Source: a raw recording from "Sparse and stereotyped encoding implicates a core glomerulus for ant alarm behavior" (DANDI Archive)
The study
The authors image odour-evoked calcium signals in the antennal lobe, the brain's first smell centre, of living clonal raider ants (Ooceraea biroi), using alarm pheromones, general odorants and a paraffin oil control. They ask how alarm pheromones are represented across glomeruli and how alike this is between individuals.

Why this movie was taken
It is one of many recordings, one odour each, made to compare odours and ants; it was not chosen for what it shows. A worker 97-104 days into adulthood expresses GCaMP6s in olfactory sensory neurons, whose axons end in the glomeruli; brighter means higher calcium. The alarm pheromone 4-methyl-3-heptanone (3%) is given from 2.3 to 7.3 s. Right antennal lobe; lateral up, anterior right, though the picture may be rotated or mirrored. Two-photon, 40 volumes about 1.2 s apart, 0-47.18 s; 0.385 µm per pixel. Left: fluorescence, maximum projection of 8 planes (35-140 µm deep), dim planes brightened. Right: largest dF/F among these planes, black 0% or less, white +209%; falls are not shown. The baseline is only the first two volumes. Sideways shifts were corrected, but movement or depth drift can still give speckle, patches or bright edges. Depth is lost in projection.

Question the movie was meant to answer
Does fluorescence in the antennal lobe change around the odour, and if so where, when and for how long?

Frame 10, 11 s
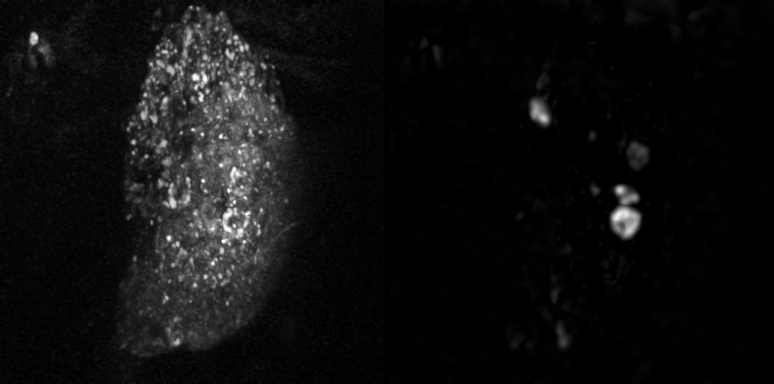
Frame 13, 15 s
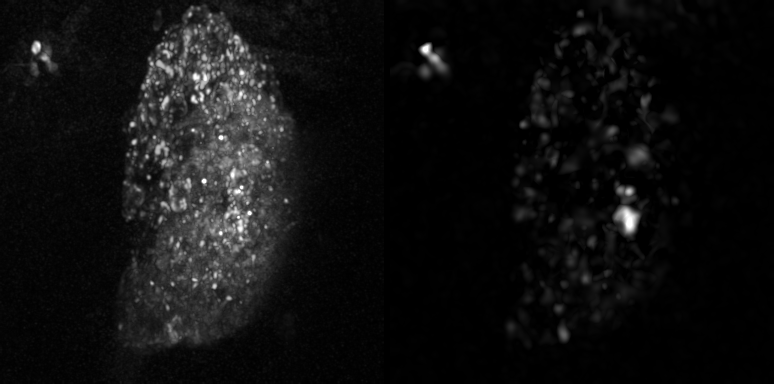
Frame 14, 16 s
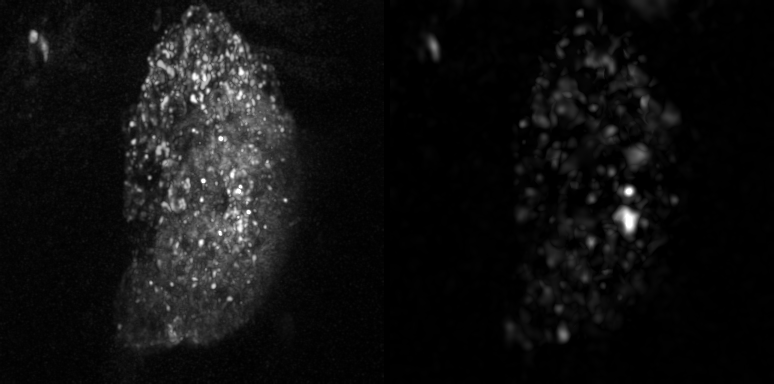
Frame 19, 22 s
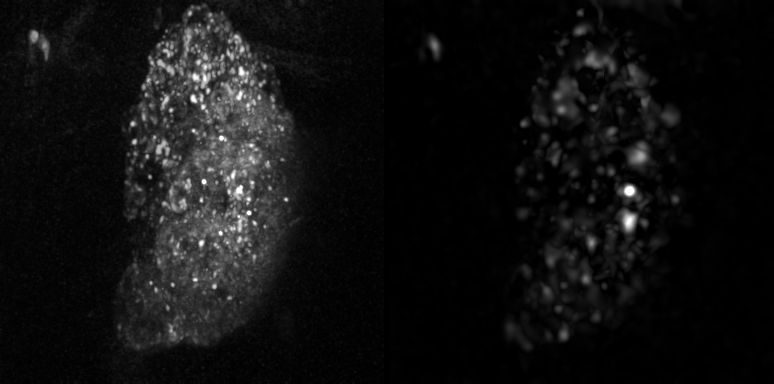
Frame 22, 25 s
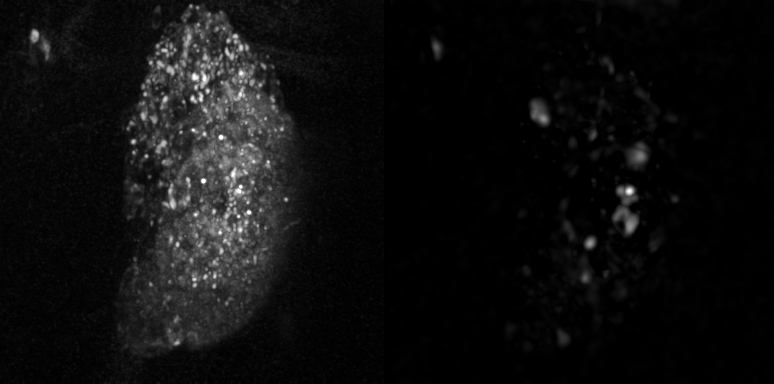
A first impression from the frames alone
Inputs to the same odour seem to switch off at very different rates. Seen: when the scattered gains collapse at 11 and 28 s, the same territories stand out. The main glomerulus falls from about 110% to 25% dF/F (values from the notes), while the posterior lateral patch and lobed neighbour lose less than a fifth. Bleaching should not spare only some territories, and slow indicator decay common to all terminals should not separate them this much. Inference: receptor types may differ in shut-off or sensitivity to lingering pheromone, or terminals may differ in presynaptic inhibition or calcium clearance. If so, the ratio between glomeruli carries time since the odour. Main weakness: the 11 and 28 s depths may not match exactly.

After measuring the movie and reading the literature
Two ant smell inputs fade at different rates
After a 5-second puff of one alarm pheromone, one spot in the ant's smell centre faded several times faster than another in all three trials that could be tested (two ants), although tissue movement in depth leaves the exact size, and the cause, uncertain.

Two limits come first. Depth could not be registered, because only maximum projections of 8 planes were available, and no paraffin-oil trial was on offer. The processing, maximum over planes with a baseline of two volumes and falls hidden, can create or hide signal as tissue moves in depth. Could it have made this result? In part: it sets how large the patch looks in a given frame. I think it did not make all of it.

When an alarm odour ends, do the responding sensory inputs fall silent together? In this recording, frames 10, 24 and 25 return to baseline depth. There the main glomerulus goes from 105 to 24 and 22% dF/F, the posterior lateral patch from 76 to 67 and 45%. Equal windows elsewhere reach at most 33%, and raw fluorescence agrees. The claim that the patch loses less than a fifth is true at one frame and false at the next. The lobed neighbour fails as a slow site: it stays bright off depth and is absent from the repeat.

I then fitted log signal against time together with local texture match. Main falls at 0.074-0.084 per second, the patch at 0.020-0.024. The repeat trial of this ant gives 0.107-0.131 and 0.031-0.035. Another ant, with almost no depth effect, gives 0.123-0.130 and 0.033-0.034 for two sites whose identity with these is unproven; a third site there also faded, from 34 to 7% over frames 9-29. So unequal fading is present in 3 of 3 testable ketone trials, from 2 ants; two of the five other movies could not be tested and the heptanol trial of this ant does not drive the patch.

Several measurements speak against a simple account. Without the depth term, the repeat shows only 15-16 s against 11-12 s. Its ratio of patch to main wanders between 0.28 and 0.73 across frames 8-25, which is bad for a clock. The second ant's slow site never returns fully to baseline and starts a frame earlier. The texture match is an unsigned measure of depth, and the frame bootstrap ignores autocorrelation.

The cause is untested. Receptor shut-off, residual odour, presynaptic inhibition, clearance and indicator behaviour all remain. The main position fades more slowly to heptanol, tau about 24 s, which hints that odour matters and not only the terminal, though other tissue may share that region.

Such diversity is expected. In flies, sensory dynamics depend on the odorant-neuron combination (PMC5696509), and terminals have prolonged responses (PMC5960692). In this ant, one glomerulus declines more slowly with age to another odour (PMC11265976), and its Figure 3 plots glomerular time courses (caption). The source paper could not be opened. What remains new is only this case.

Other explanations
1. Depth gating alone (about 20%). For: the patch reads 67, 45, 20% over frames 24-26 and 48, 32, 24, 12, 47 over frames 9-13 of the repeat; only maximum projections of 8 planes 15 um apart are available. Against: depth-matched pairs agree, the adjusted difference stays above zero in 3 of 3 trials, the second ant shows almost no depth coefficient, and the patch stays at 0-5% in matched heptanol frames of the same ant (5 and 9-12).
2. Residual odour acting on a more sensitive receptor (a cause within the best explanation, not separable). Needs a concentration series and odour measured at the antenna; neither is available here.
3. Indicator non-linearity (cause, not excluded). Against it as the whole account: the slow site has the lower peak (76 against 105%).
4. Permanent shift in depth or baseline adding a false plateau (about 5% as full account). For: the second ant's slow site ends at 16-24%. Against: in the first ant's repeat the patch returns to 3-7% in late matched frames.
5. Bleaching: rejected, lobe median falls only from 0.96 to 0.875 between frames 10 and 24.
6. Spontaneous re-activation near 28 s: not excluded in this single trial.

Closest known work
NEAREST IN KIND: PMC5696509 (opened, passages): Drosophila sensory neurons; response dynamics depend on the odorant-neuron combination, phasic responses return in seconds, slow ones do not finish in 15 s. Differs: fly, antenna, general odorants.
NEAREST IN ANIMAL: PMC11265976 (opened, passages): same ant species, indicator and odours; plots glomerular time series and reports slower decline of the 3-hexanone response in PGb in old ants. Differs: compares ages, another odour, 48%; the passages read do not compare decay between glomeruli.
PMC5960692 (opened, passages): Drosophila axon terminals in glomeruli show on, off and prolonged responses; post-odour patterns in axons did not predict odour identity.
PMC3499765 (abstract only): dynamics depend on receptor type.
LEFT AS NEW: only the case, unequal fading among ant sites for one alarm pheromone at 3%.

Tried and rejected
Lobed neighbour as a slow site: rejected. Unadjusted patch fit in this movie (tau 31-47 s): too few matched frames to rely on. Bleaching and display ceiling: rejected. Depth mismatch of frames 10, 24, 25 as full explanation: not supported. rec_15992727 and rec_16004673 as tests: texture correlation mostly 0.5-0.8 during the response, values jump with depth. Third site here (row 154, col 248): 1.43-fold from frame 11 to 22 but 0.70 from 10 to 24, not interpretable. Ratio as a clock: the repeat trial speaks against it.

